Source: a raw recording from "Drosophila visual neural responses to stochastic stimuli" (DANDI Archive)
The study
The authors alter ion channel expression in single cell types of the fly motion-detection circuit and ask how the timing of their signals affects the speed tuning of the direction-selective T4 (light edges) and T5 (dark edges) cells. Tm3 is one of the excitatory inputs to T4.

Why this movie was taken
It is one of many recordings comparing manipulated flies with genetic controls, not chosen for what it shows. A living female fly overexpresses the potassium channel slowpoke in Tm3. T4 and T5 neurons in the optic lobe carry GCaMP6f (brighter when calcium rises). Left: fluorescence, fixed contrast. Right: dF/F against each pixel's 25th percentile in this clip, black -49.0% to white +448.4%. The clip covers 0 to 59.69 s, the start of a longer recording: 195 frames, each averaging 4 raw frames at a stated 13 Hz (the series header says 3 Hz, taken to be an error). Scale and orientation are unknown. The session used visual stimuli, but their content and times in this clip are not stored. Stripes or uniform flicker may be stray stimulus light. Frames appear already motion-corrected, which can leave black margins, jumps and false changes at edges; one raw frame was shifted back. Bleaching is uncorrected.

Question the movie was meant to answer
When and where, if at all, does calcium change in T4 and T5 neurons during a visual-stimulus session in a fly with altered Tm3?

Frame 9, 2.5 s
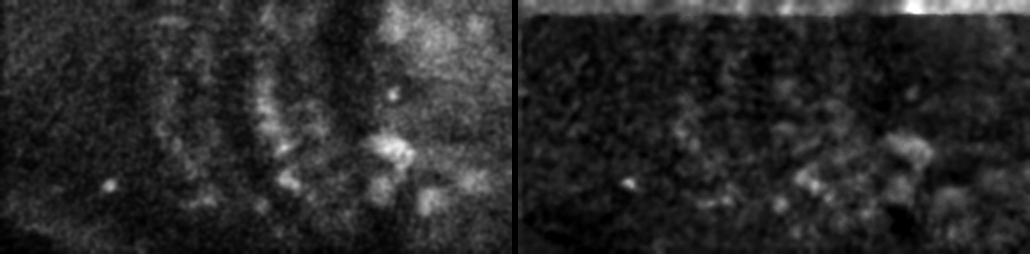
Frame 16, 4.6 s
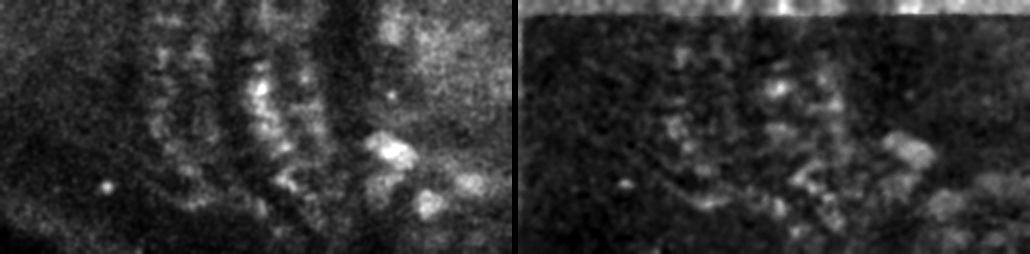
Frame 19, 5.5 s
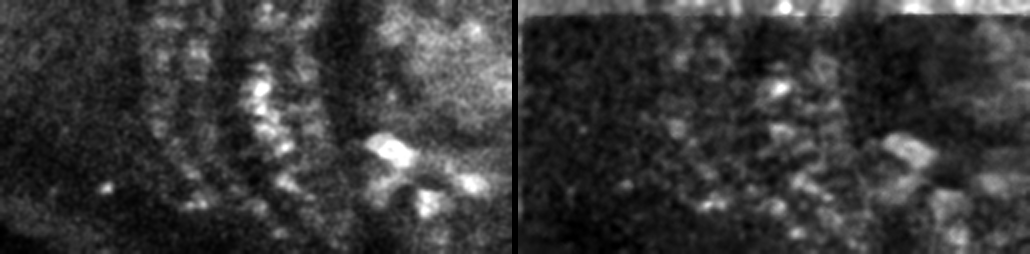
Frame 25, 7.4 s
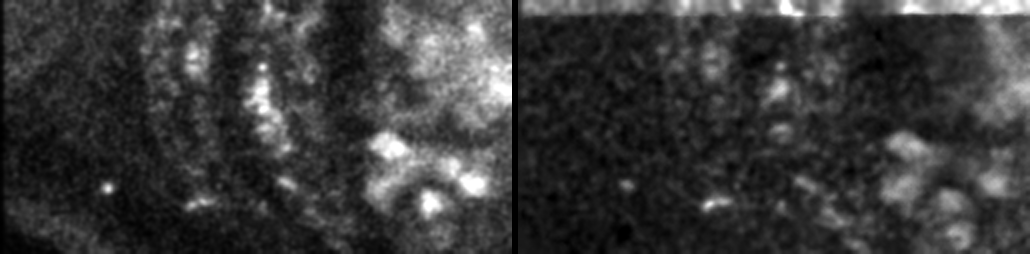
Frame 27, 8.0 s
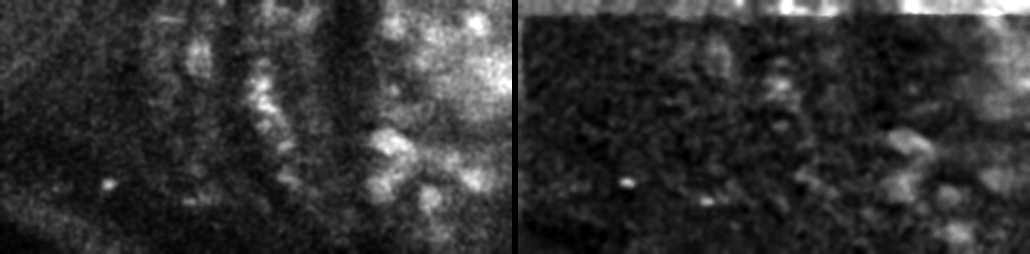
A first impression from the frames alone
The same neuropil patches light up in separate episodes, perhaps tied to the light cycle. Seen: the largest patch of 2.2 to 9 s and the near-edge patch of 50.8 to 55 s appear at about the same place. The deeper patch is bright in about one place near 3 to 8 s, 27 to 29 s and 51 to 53 s. The notes treat these as separate events. The glow falls at about 21 to 27 s and 45 to 50 s, a spacing near 24 s, and the deeper patch brightens late in or just after each fall. Stepping back one cycle puts an earlier fall near 0 s, so the early patches, judged mostly non-visual, could share that phase. The near-edge patch stands out in the early and last episodes but only weakly near 27 s, as alternating edge directions might give. Inference: these may be discrete local groups of T5 (or T4) dendrites driven at one stimulus phase. Against this, no glow change is recorded before 9 s, the brain was moving early, and an elastic return to one depth would also revive the same patches.

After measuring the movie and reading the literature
One spot brightens again after stimulus light falls
In one fly's visual system one bright spot lit up at the same place after both falls in stimulus light seen in a one-minute clip, and a neighbour clearly after only one of them, which fits ordinary responses to passing dark edges but is too few repeats to prove it, while the first big flare came as the brain shifted and with no fall in light visible.

Tests that this finding needs but that could not be run come first: more than two light cycles, the stimulus log and a z-stack. Cause and mechanism are therefore inferred.

T4 and T5 cells signal moving light and dark edges. The first reader proposed that the same patches flare three times at one phase of a light cycle. What survives is smaller. In one fly, the deeper patch brightens after 2 of 2 observed falls in stray stimulus light, and its neighbour clearly after 1 of 2.

The deeper patch returns to within about 2 displayed pixels. The neighbour returns 5-7 pixels away and smaller, so its identity is less sure. Falls end at 24.9 and 49.2 s, and the deeper patch rises at 25.5 and 50.5 s.

A return to one depth is an unlikely cause of these late episodes. At matched motion-correction offset, the deeper patch is about three times brighter at 26.5-29 s than in flanking periods, while a control area is no brighter; the last episode behaves alike for both patches. Image structure then matches its neighbours in time (0.94), not the early plane (0.63). Still, regression on offset and structure absorbs 65-69% of the variance, and the remaining excess is modest.

The first flare should be kept apart. If the cycle had run earlier, light would still be dropping in the first 2.5 s; in this fly and rec_15982684 it is already at its floor. The flare appears as a large image shift ends and fills 53% of layer blocks. A single phase for all three is contradicted.

Ordinary dark-edge responses fit the late episodes best. In this fly, peaks move down the layers during both falls, with the deeper patch last, and layers in 4 of 5 other flies burst on the ramps. Three results go against this or limit it. The patches stay bright for 4-7 s. No matching patch exists in 0 of 4 usable other movies. The idea that alternating direction explains the neighbour fails here: peak order reverses between cycles in 2 of 5 other flies but keeps its sign in this one. Chance alignment of two events stays possible, at about 25%.

Whether the patches are cell bodies or dendrites is untested. Averaging and smoothing could not create them; motion correction could shape the first onset. Edge responses and edge probes at session start are established (PMC8769539; PMC13211874). The source paper could not be opened. Nothing here points to the potassium channel manipulation.

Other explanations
1. Return to one depth: about 10% for the late episodes. Against, at matched motion-correction offset: deep 725/753/852/834 at 26.5-29 s against 270/263/261/227 in flanks (control 481/458/450/452 against 488/489/477/505); at 50.8-54.5 s near 529/534/394 against 318/319/252 and deep 465/563/601 against 281/320/290 at 55.7-59.7 s (control flat). Patch-masked structure at 50.5-54 s correlates 0.94 with before and after, 0.63 with 5-8 s. For it: in-plane offset is only a proxy for depth, and regression on offset and structure scores explains 65% (near) and 69% (deep) of variance after 10 s. The residuals still show deep +190 and +86 (sd 79) and near +108 at 50.5-54 s (sd 57), control +3; the excess is modest, 1-2.4 sd. Live for the 2.2 s onset.
2. Spontaneous or movement-linked activity matching the cycle by chance: about 25%. Two falls cannot exclude it.
3. Stray light as the signal: excluded for the late episodes; the patches brighten with glow at or near its floor.
4. All three episodes one light phase: about 7%; no fall tail at t=0 in the two movies where it could be seen.
5. Effect of slowpoke in Tm3: cannot tell; absent in 2 of 2 other same-genotype flies.

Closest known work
Nearest opened: PMC8769539 (passages): T4/T5 GCaMP6f responses to ON and OFF edges in several directions are used to identify units; same indicator and cells; differs in recording axon terminals, with cell bodies only a depth reference. PMC13211874 (opened, passages): every T4/T5 recording starts with ON and OFF edges in four directions, resembling this clip's first minute; different lab and manipulation. PMC8371135 (opened, passages): T5 dendrites respond to moving OFF contrast. PMC5047565 (opened, passages): local patches of T4/T5 terminals responding to motion. PMC5582866 (not opened, abstract): T4 ON and T5 OFF direction selectivity. Left as new: only that compact bodies beyond the gap do this, in one fly and two cycles, with compartment unproven; not enough to claim novelty.

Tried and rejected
Depth as full predictor of the late episodes: offset-matched tests, masked structure and regression argue against, though regression absorbs much variance. Earlier fall near 0 s: contradicted. Glow as source: rejected. Patch finder in five other movies: 0 of 4 usable, 1 discounted; it recovers the deep patch in main, 1 both-fall pair. That finder also gives 9, 4, 10, 1, 4, 3 and 6 peaks in the various windows of main, so single-window peaks mean little. Block repeat test: main 11 of 96 blocks with r>0.6 at 24-25 s, none at 21.5 s or less; others 6 of 60, 1 of 48, 3 of 36 at 24 s; blocks are dependent and bursts are few, so no p value. Alternating direction: reversal in 2 of 5 others, not in main.
Processing: frames are 4-raw averages, motion-corrected, smoothed 1 px, 8-bit. Averaging and smoothing cannot make a multi-second patch fixed over a flat control. The dF/F panel was not used. Motion correction or plane change could make the 2.2 s onset. The 60 s excerpt of a 12,762-frame recording is what limits the phase test to two falls; later cycles were not available.

